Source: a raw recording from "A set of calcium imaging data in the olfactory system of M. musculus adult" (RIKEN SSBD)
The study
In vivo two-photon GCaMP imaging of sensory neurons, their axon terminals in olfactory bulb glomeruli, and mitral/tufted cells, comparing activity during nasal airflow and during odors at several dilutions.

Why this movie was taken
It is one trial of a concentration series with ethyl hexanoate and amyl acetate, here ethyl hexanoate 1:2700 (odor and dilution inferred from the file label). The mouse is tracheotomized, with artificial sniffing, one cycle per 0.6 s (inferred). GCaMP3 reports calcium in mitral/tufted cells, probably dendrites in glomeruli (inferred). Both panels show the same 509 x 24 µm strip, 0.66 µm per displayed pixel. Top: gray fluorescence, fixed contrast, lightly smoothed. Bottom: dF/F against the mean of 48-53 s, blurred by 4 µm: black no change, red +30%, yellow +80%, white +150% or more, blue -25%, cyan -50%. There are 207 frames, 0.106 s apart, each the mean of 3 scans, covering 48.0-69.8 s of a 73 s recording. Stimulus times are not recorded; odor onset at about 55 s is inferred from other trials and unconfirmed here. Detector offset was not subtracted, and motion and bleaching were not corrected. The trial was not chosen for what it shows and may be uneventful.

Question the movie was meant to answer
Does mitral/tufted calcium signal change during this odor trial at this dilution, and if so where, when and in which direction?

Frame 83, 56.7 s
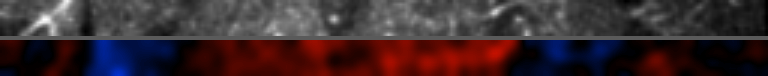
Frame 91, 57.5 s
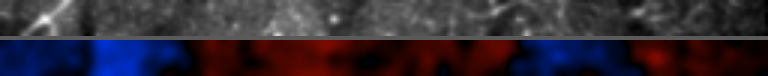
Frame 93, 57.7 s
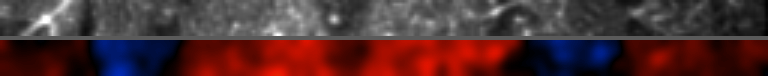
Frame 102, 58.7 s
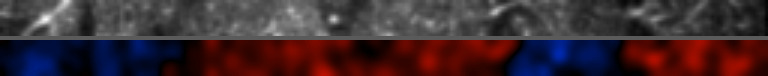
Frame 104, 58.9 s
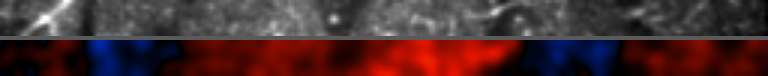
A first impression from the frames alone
Central response appears larger at the weaker odor dilution. From the notes, the mean central rise during odor is about 4% at 1:100, 13% at 1:900 and 17% in this 1:2700 trial. Feedforward drive alone should grow or saturate with concentration. Inference: stronger odor may recruit more inhibition or depress receptors, but trial order, adaptation from earlier exposure and baseline drift are equally possible with one trial per dilution.

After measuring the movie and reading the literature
Weaker odor excites three glomeruli more
In one mouse, output-cell calcium in three imaged regions rose less during a strong dose of ethyl hexanoate than during two weaker doses, but each dose was tried once, so neither its repeatability nor its cause, such as inhibition, was tested.

The tests that would settle the cause were not possible: each dilution was given once, in one mouse, and neither sensory input nor inhibition was measured.

Mitral and tufted cells carry odor information out of the olfactory bulb. Their dendrites in each glomerulus are excited by sensory axons and restrained by inhibitory neurons, so more odor need not mean more output.

What is seen: all three regions that rose with weak ethyl hexanoate rose less with strong odor. At 1:100, 1:900 and 1:2700 the tissue left of the bright spot rose 2.3, 7.7 and 11.1%, the tissue right of it 4.0, 13.2 and 17.4%, and a far-right region 1.2, 4.2 and 8.5%. These come from the color panel; my first values from the clipped gray panel were about twice too large. The weakest odor beat the strongest in 9 of 9, 9 of 9 and 8 of 9 sniff cycles. Motion does not explain it. The middle rank is weak. Also, after 66 s the trials differed by 6.6-9.9% in the opposite direction, so slow change between trials is comparable with the effect, and in the left region slightly larger.

The gap around the bright spot rose about equally at each dose, and longest after 1:100, so the strong odor arrived. Amyl acetate gave the ordinary ranking clearly in two regions and as a near tie in a third.

What is inferred: inhibition masking excitation fits the late climb of the right-hand glomerulus at 1:100, the weaker airflow-locked rhythm at 1:100 than 1:2700 in 5 of 6 regions, and similar post-odor levels at all doses in two of three regions. Against it, suppression was dose-ordered in only one of three non-rising regions, the far-right region kept its inverse ranking after the odor, and the post-odor surge also occurred where odor gave no rise. Residual odor or relief from receptor block could give the same surge. I put inhibition at about 45%. Trial order or variability (about 30%) is the main rival, since file numbers run from strong to weak.

The phenomenon is documented. Subramanian et al. 2025 (PMC11908152) report that nearly half of mitral/tufted glomeruli increase then decrease with concentration, beside normally rising neighbours, and model it with interglomerular inhibition. What remains is an unreplicated example with another odor under artificial sniffing. The source paper could not be read; only the file label hints that it plots these trials.

Averaging and display: each frame is the mean of three scans and the map is blurred by 4 um, too little to create a ranking across wide regions, but the strip shows one thin plane and excerpting leaves only 7 s before the odor.

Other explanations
1. Trial order, adaptation or state drift between trials, or plain trial variability: about 30% (raised). FOR: file numbers 29, 31, 32 run from strong to weak, so rank and order are confounded if files are in acquisition order; late-trial differences of 6.6-9.9% show slow change of similar size; focus differs slightly (field correlations 0.94-0.97). AGAINST: late differences have the opposite sign; the gap response during odor is not ordered.

2. Receptor or sensory-neuron effects (block, desensitization, odor-suppressed receptors): about 20%. FOR: input not imaged; a post-odor surge could be relief of block. AGAINST simple desensitization: the 1:100 response rises through the odor in G4.

3. Artefact of motion, bleaching, display or baseline division making the 1:100 deficit: about 4%. The display inflated my first magnitudes twofold, but the order survives in the color panel and the shift test. Bleaching cannot be separated from late undershoot.

4. Wrong labels or no odor at 1:100: about 1-2%. Against: odor-locked gap signal of equal size that lasts longest at 1:100.

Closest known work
Nearest, opened: PMC11908152, Subramanian et al. 2025. Same: two-photon calcium imaging of mitral/tufted glomeruli in mice; nearly half increase then decrease with concentration, 53% of non-suppressed ones show some non-monotonicity, others in the same field rise normally; modelled by interglomerular inhibition; stated to be a smaller response during odor, not rapid adaptation. Differs: awake mice, other odors, repeated trials; here tracheotomized with artificial sniffing, GCaMP3, ethyl hexanoate, one trial per dilution. Left as new: only this odor and preparation, unreplicated.

PMC5517565 (passages opened): output falls less than receptor input as concentration drops (51% vs 88%); no inversion in the passages read.

PMC4863144 (passages opened): GCaMP2 mitral/tufted glomeruli; sigmoid curves were selected for fitting.

PMC4219419 (passages opened): cell responses at 5-50 ppm; nothing on inversion in the passages read.

Not opened, abstracts only: PMC5890244, PMC4937346, PMC4585128.

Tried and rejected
- My own earlier magnitudes, resting-F comparison and absolute-dF argument from the gray panel: withdrawn after decoding the color panel.
- Claim that cells recover fully after strong odor everywhere: narrowed to 2 of 3 regions.
- Baseline choice: four windows tested, order unchanged.
- Lateral motion: simulated 2 px shift moves gray G3/G4 means by no more than about 1%.
- Missing odor at 1:100: rejected by the gap signal.
- Measurement unable to show a rising curve: amyl acetate gives one in G4 and G5, though those trials have a shifted field.
- Inferring acquisition order from alignment: inconclusive.
- Movie _30: refused.

